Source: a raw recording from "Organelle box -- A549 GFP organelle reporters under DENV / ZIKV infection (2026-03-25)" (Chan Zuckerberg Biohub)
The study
Live A549 human lung adenocarcinoma cells, each well carrying one GFP-tagged organelle marker, were imaged in 3D every 6 hours on a spinning-disk confocal in two uninfected wells, one dengue-infected well and one Zika-infected well.

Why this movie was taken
It is one uninfected control field, from well A3, in a collection made to compare organelle reporters with and without infection. It was not chosen for what it shows and may be uneventful. Left panel: GFP-tagged ACTB, a marker for the actin cytoskeleton, as a maximum projection that may not span the cells' whole depth, reduced in size and shown with gamma 0.7; the brightest parts can saturate. Right panel: label-free phase of the same field, reconstructed from brightfield, one plane. Scale 0.353 µm per pixel. There are only 4 frames, at 0, 6, 12 and 18 h after the first, so cells can move, divide or detach unseen between frames. Contrast is fixed; bleaching, drift and focus are not corrected. Fields of one well may overlap and are not independent replicates.

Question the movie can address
Without virus, what do the number, arrangement and shape of the cells and their ACTB signal do over 18 h, if anything?

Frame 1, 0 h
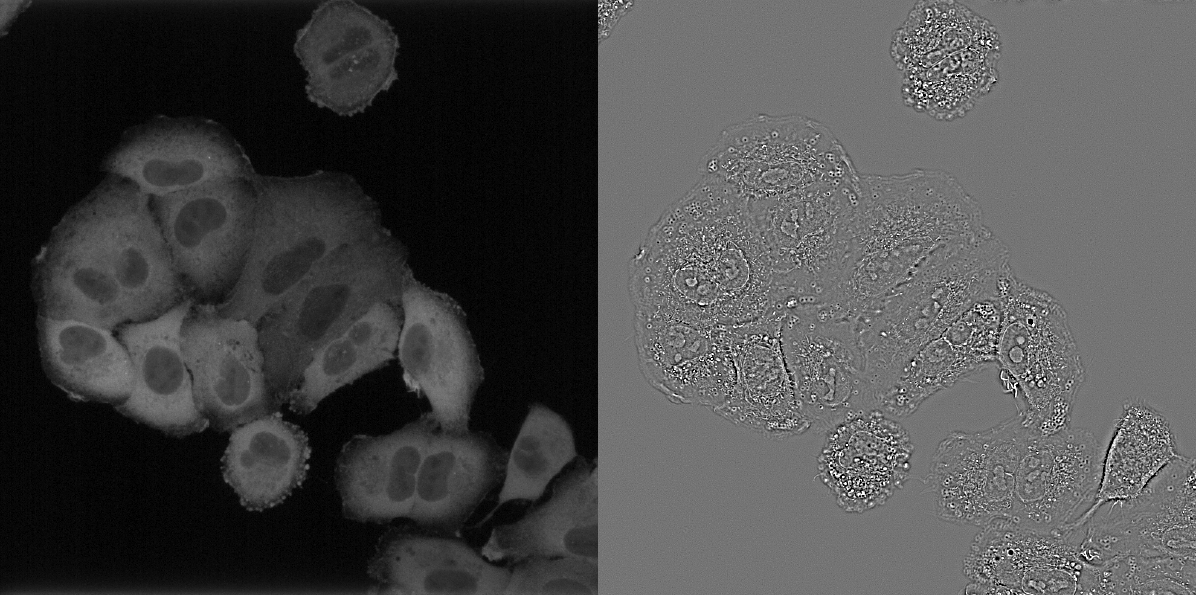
These A549 cells are epithelial and grow as adherent islands, held to the substrate and to each other while actin reshapes their edges. Actin cycles between soluble monomers and filaments: branched networks push out lamellipodia and ruffles, while myosin-bound bundles pull and brace the cell. GFP-ACTB reports both pools, so a diffuse signal need not mean filaments. As an uninfected control, this field shows what growth, migration and division do by themselves, the baseline for judging dengue or Zika effects.

At the start, the cells are mostly well spread and attached. About ten form a cohesive island, with a few more nearby and two rounder, isolated cells. ACTB fills the cytoplasm and is weaker over the nuclei; thick stress fibres are not obvious, as the soluble pool probably masks finer filaments. Small bright protrusions stud the free margins, most densely around the rounder cells, and a ruffle-like tuft marks one cell bordering the gap. Beside it, a neighbour's smooth, inward-curving edge suggests tension between its attachments. The broad, thin cells are dimmer than compact ones, through either reporter level or thickness. Several cells hold paired or lobed nuclei, which could reflect recent division or failed cytokinesis; one frame cannot tell. No cell is clearly in mitosis.

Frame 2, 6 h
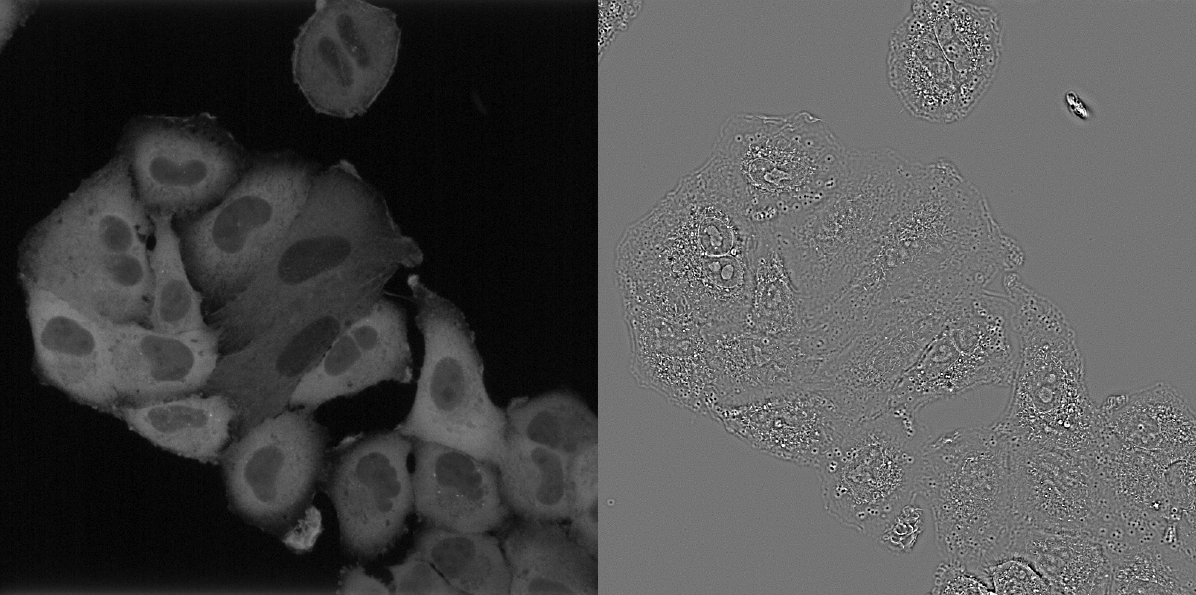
The cells remodel their contacts while staying attached and spread: the island stays together but swaps neighbours and is not static. The bright cell bordering the gap has pulled its upper end off the island, keeping only a thin thread to it, probably a retraction fibre, and broadened its contact with the lower group. Its ruffle-like tuft is gone. The neighbour's inward-curving edge persists, consistent with sustained tension.

The rounder cell below has probably flattened and joined the island, as its studded margin gives way to a smoother one. The paired nuclei beside the gap now appear to lie in two cells with a small opening between them, so that pair was probably two abutting cells, perhaps sisters.

The island's left side seems to hold an extra cell, from an unseen division or rearrangement. The dim cells now show faint aligned fibres and fringed edges, suggesting contractile bundles. A small, crumpled ACTB-rich body below could be a ruffle or a cell fragment.

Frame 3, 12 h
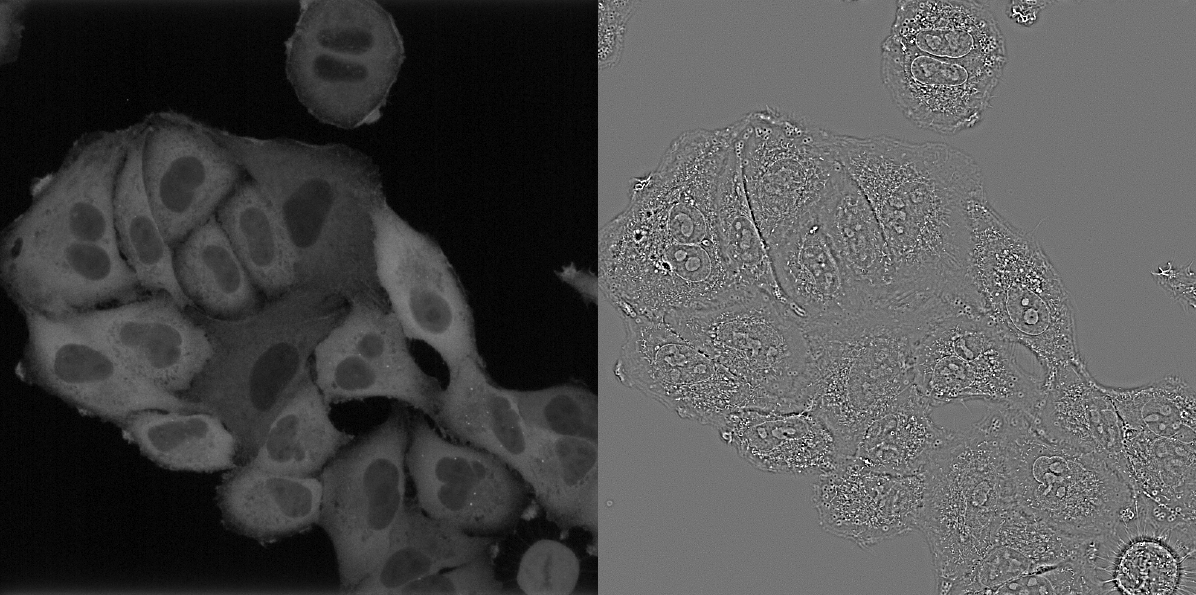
The island is closing its gaps and probably adding cells by division, and one cell at its lower edge is in mitosis. That cell has rounded to about 22 µm across, tethered by radial retraction fibres. ACTB has spread through the whole cell, with no nucleus left to exclude it, except for a straight bar across the middle about 12 µm long and 2-3 µm wide. This is what a metaphase plate looks like edge-on: condensed chromosomes exclude actin after the nuclear envelope has broken down. Simple detachment would leave an intact nucleus, so it fits poorly.

The bright cell that had nearly let go has migrated up and re-attached broadly along the dim cell's margin, so its retraction was temporary. The neighbouring cell, which carries two unequal nuclei in one cytoplasm, has spread across to meet the cells on its far side, narrowing the gap and splitting it in two. The openings keep smooth, inward-curving edges, consistent with contractile tension between new attachments.

In the upper island, two compact cells lie side by side where one broader cell lay, and each nucleus is smaller than the one it replaces; they are probably sisters from an unseen division. Another extra cell near the lower gap could be a daughter or a migrant. The isolated cell's paired nuclei have turned but not separated. The crumpled ACTB-rich body is gone, its fate unseen.

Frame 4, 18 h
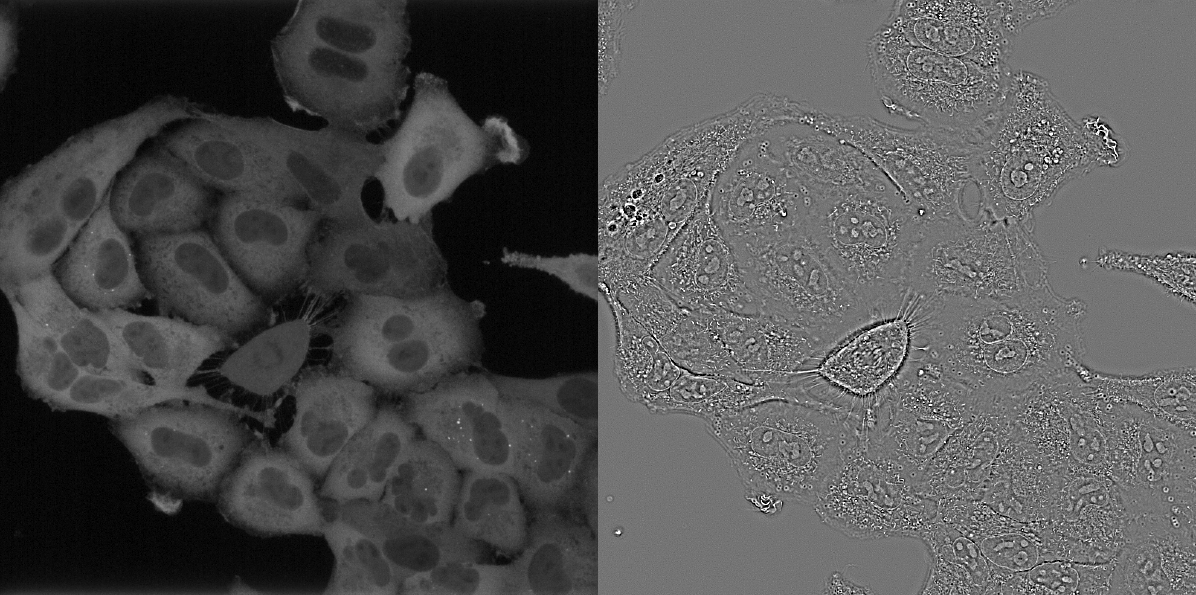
The island keeps dividing and closing ranks, and a second cell is probably entering mitosis. The broad dim cell in the island's middle appears to have drawn in to a compact body tethered by many retraction fibres, its ACTB about 1.5 times brighter, as expected of the same reporter in a thicker cell. Inside it ACTB is no longer dim across a whole nucleus: it is as bright at the centre as in the cytoplasm, with only a faint dark ring roughly 7-10 µm across. Chromosomes form such a rosette in early prometaphase (PMC5832872), so this is probably prometaphase. Retraction fibres alone would not show that, since detaching interphase cells leave them too (PMC10165398).

The metaphase cell is gone from the lower edge and spread cells occupy its place, which fits completed division without proving it. In the upper island, two dim cells lie where one broad dim cell lay, their nuclei about half the size of its nucleus, so they are probably daughters sharing its low reporter level. On the island's lower left, a cell that seemed to have one nucleus now appears to hold two and a small micronucleus in one cytoplasm, suggesting a mitosis with faulty segregation and no completed cytokinesis.

Both earlier gaps have closed. The bright cell's nucleus has travelled about 50 µm along the island's edge, if it is the same cell, and it extends an ACTB-rich ruffle outward. The isolated cell now touches the island; its nuclei have stayed paired throughout, favouring stable binucleation over recent division.

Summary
These A549 cells grow as an epithelial sheet: actin protrusions extend their edges, contractile bundles pull against attachments, and contacts hold the cells together while they swap neighbours and divide. GFP-ACTB reports both soluble and filamentous actin, so the cytoplasm stays diffusely bright and most filaments are masked. Because intact nuclei and condensed chromosomes exclude it, it also marks mitosis in negative.

At 0 h a spread island borders a gap, with two rounder cells set apart. By 6 h the rounder cell below has probably flattened into the island, the bright cell at the gap holds by a thread, and faint fibres show more clearly in the dim cells. By 12 h the gap has narrowed and split, and a rounded cell on retraction fibres carries a metaphase plate, seen as a dark bar across otherwise even ACTB. By 18 h these gaps are closed, the lower group is crowded and the upper isolated cell touches the island. The bright cell, if tracked correctly, has moved about 50 µm along the island's edge with a new ruffle. One dim cell has contracted onto retraction fibres, opening small spaces around it; its nuclear exclusion is lost except for a faint dark ring, so it is probably in prometaphase.

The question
Partly answered. Without virus, cells in view rise from about 19 to about 30 (0 and 18 h, including cells cut by the edge), through division and some entry from outside. Cell cover rises from about 42% to 64% of the field, so the cells become more numerous and locally compact while the island rearranges and closes its gaps (6–18 h). Mean ACTB brightness over the cells stays within about 5%, mainly cytoplasmic and nucleus-sparing outside mitosis, without a field-wide shift into fibres; ruffles and retraction fibres change locally. Rounding at 12 h and strong contraction at 18 h both look mitotic, and another uninfected field of this well also has a rounded cell on retraction fibres at 12 h, so rounding alone does not indicate infection. Six-hour gaps hide most divisions and make some identities uncertain. One field cannot give a rate, and the soluble pool limits what can be said about filaments.

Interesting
1. Binucleate cells persist, and another may form. The upper isolated cell, a left-edge cell and a cell with unequal nuclei appear to keep two nuclei in all frames. At 18 h a lower-left cell holds two nuclei and a micronucleus where a cell with one nucleus lay at 12 h. This favours failed cytokinesis, with missegregation in the uneven cases; fusion is possible. Confidence is fairly high for persistence, moderate for the new case and low for cause. Membrane and DNA labels imaged every few minutes would test it.

2. Reporter brightness seems to run in families: two dim neighbours at 18 h, with nuclei about half the size, lie where one dim cell was at 12 h. Heritable expression or tag dosage could explain this, but thickness also matters, as the brighter contracted dim cell shows. Confidence is moderate. Lineage tracking with volume-normalised GFP would separate these.

3. ACTB-bright puncta appear in several cells, not one lineage: in the isolated cell at 0 h, in a lower cell with a lobed nucleus at 6 h, in that cell's area and a neighbour at 12 h, and most strongly in two adjacent lower-right cells at 18 h. They could be actin-coated endosomes, aggregates or autofluorescent lysosomes. Another uninfected field shows them too. Confidence is high that they occur without virus, low for identity. Phalloidin, endosomal and lysosomal markers, and an untagged control would distinguish them.

